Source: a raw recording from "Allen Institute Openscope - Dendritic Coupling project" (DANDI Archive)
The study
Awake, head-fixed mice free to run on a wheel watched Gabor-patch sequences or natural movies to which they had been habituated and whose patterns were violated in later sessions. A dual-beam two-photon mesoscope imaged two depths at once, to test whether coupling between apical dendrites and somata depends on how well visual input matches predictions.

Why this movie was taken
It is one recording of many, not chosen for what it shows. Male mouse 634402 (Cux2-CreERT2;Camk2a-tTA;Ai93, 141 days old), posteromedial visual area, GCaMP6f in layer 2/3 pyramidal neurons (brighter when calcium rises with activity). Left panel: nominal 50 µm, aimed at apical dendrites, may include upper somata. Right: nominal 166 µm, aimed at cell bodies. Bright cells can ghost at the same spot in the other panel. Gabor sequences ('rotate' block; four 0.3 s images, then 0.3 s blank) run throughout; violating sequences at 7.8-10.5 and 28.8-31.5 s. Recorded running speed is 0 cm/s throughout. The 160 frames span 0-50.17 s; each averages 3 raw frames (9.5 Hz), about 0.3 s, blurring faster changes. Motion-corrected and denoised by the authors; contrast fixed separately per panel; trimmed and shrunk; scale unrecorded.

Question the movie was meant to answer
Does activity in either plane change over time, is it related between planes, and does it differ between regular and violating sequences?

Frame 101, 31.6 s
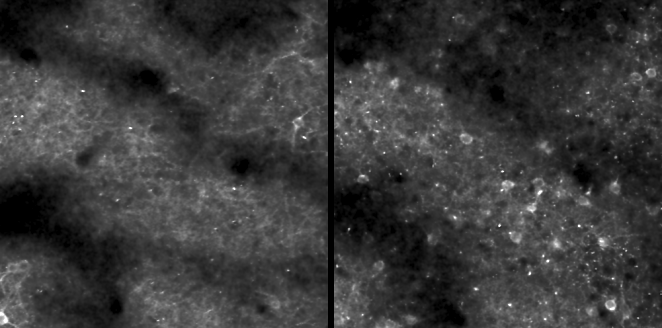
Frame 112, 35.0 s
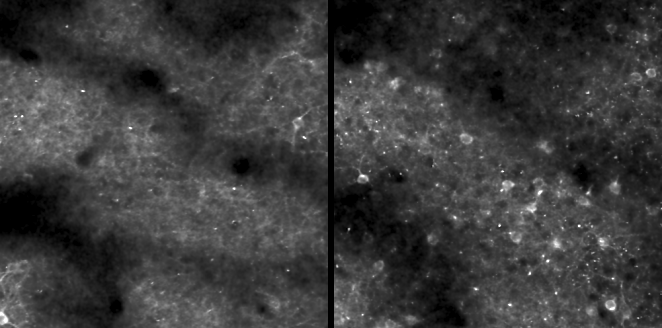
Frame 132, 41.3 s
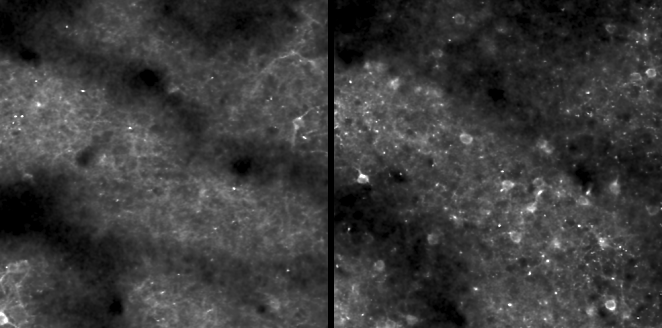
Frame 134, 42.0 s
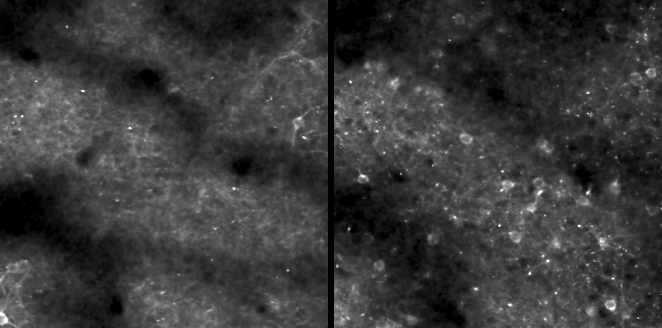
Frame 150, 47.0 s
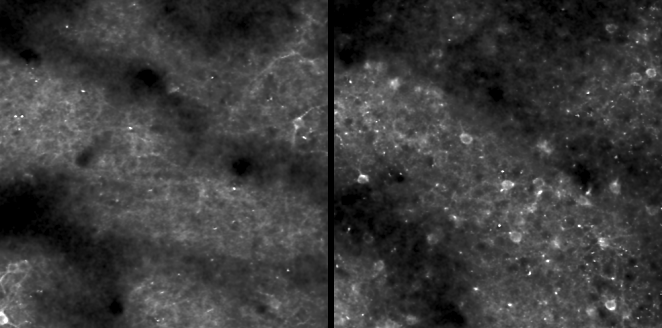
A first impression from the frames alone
The main bursting neuron seems to answer every second sequence for a stretch, not every sequence. By the notes, its bursts peak near 35.3, 38.2 and 41.3 s. These follow sequence onsets at about 34.8, 37.8 and 40.8 s, with the onsets between them skipped. The earlier pair at 9.8 and 12.6 s (onsets about 9.3 and 12.3 s) has the same spacing of two 1.5 s cycles. The notes report sequence timing but not this alternation. Possible causes are suppression lasting about one cycle after a burst, an internal rhythm near 3 s that sequence onsets gate, or chance. The pattern ends with the bursts at 42.9, 45.4 and 46.5 s, and only three intervals support it, so it is a lead, not a result.

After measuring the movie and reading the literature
Neuron's every-second-sequence firing is probably chance
A visual-cortex neuron brightened three times about 3 s apart, near the start of every second picture sequence, but only 5 of its 10 responses were followed by another two sequences later, 3 of 10 were followed by one in the very next sequence, and a distant neuron shared 6 of its 10 events, so a private every-second-sequence rule is not established.

Tests that would decide this, using sequence orientation, pupil and the whole session, cannot be run on the 50 s excerpt. What follows is about one cell in one movie.

A layer 2/3 neuron beside a vessel in area PM was said to answer every second Gabor sequence. Its calcium transients are real: soma and dendrites brighten in place against a flat background. Bursts near 35.3, 38.2 and 41.3 s lie close to onsets at 34.8, 37.8 and 40.8 s, and the two sequences between carry almost no drive. The earlier pair near 9.8 and 12.6 s is there too.

An alternating rule does not follow. Of 10 responses, 5 are followed by one two sequences later and 3 by one in the very next sequence; 3 of 9 intervals are near 3 s. The burst at 42.9 s, one sequence after the claimed run, is among the largest, which is hard to square with suppression lasting one cycle. Random placement gives a run this long in 28% of draws, or 14% within the active epochs. Some measures lean the other way: a skip-one test of this cell (p 0.04), two successive near-3 s intervals (2%), lag-two correlation (p 0.006-0.03) and 3 s power in a short window. None is corrected, and all follow from a pattern already seen.

Across five Gabor movies, 4 of 126 regions pass the skip-one test at 0.05, about what chance gives, and this cell is one of them. A similar detector recovered 179 of 180 clean alternating trains injected into this movie, though a ragged train of 4-5 events would be missed more than half the time. The same mouse's earlier session has a soma at this place but no events to test.

The firmer result is shared timing. Six of 10 events begin within 0.35 s of an event in a neuron about 170 pixels away, against 1.5-2.0 expected after jitter (p about 0.001 or less), and the correlation survives removal of any one of three joint events. The timing is therefore not wholly private to the cell. What the cells share is untested. Orientation, redrawn for each sequence in sister studies, is one candidate; brain state is another.

Averaging and denoising blur onsets but cannot make bursts 3 s apart; choosing an excerpt and a run within it can. No paper on this dataset was found. The nearest opened, PMC10192216, describes the design without alternation in the passages read. I take chance spacing with partly shared drive as likeliest, about 70%.

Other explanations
1. A common drive, stimulus or state, that itself comes about every 3 s for this epoch: about 22%. For: 6 of 10 events shared with B, 3.0 s power raised in 34-42.5 s. Against: B's third event of the run starts at 40.4 s, in the sequence before A's 41.0 s, and B fails the alternation test (p 0.11); drive in A is only weakly related to global rises (0.13, fraction 0.08).
2. Suppression private to the cell for about one cycle: about 4%. Against: 42.9 s burst, one of the largest, one sequence after the claimed run; 3 of 10 next-sequence responses; sharing with B. For: 2 of 2 empty sequences between the three bursts.
3. Internal rhythm near 3 s gated by onsets: about 3%. Against: 3 of 9 intervals near 3 s; the third rise precedes its onset. For: the raised 3.0 s power in the short window.
4. Imaging artefact: about 1%. Against: soma and dendrites brighten in place with flat background. The weaker copy in the left panel is expected crosstalk. A and B lie in the same plane at different places, so between-panel ghosting cannot produce their agreement.

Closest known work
Nearest opened: PMC10192216 (passages), same 1.5 s Gabor design with per-sequence orientation and single-sequence responses plotted; different mice and dataset; no alternation in the passages read. PMC10860604 (opened, passages): same design, pattern-violation selectivity in somata and dendrites; not alternation. PMC10849505 (not opened, abstract): sequence timing in mouse V1. PMC7018721 (not opened, abstract): sparse, variable responses. A search for alternating responses found no match. What is left as new: nothing established, since one cell's three-burst run is not distinguished from chance.

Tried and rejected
Artefact check by background, clipping count and ghost trace: bursts are real. Averaging three raw frames (0.3 s) and the authors' denoising can blur onset times by a few tenths of a second, so the apparent pre-onset rise of the 41.3 s burst is suggestive only; they cannot create or erase burst-sized events 3 s apart. The excerpt matters more: 50 s was cut from a long session, and the run was picked from within it, so selection could produce the pattern. Hidden responses in skipped sequences: none of burst size. My earlier argument that there is no 3 s power is withdrawn as strong evidence: the short window shows some, and the synthetic control shows the whole-movie spectrum is insensitive. Positive controls for the alternation test were run. The ROI finder includes some puncta as well as somata. The renewal, lag-2 and short-window tests are post hoc.

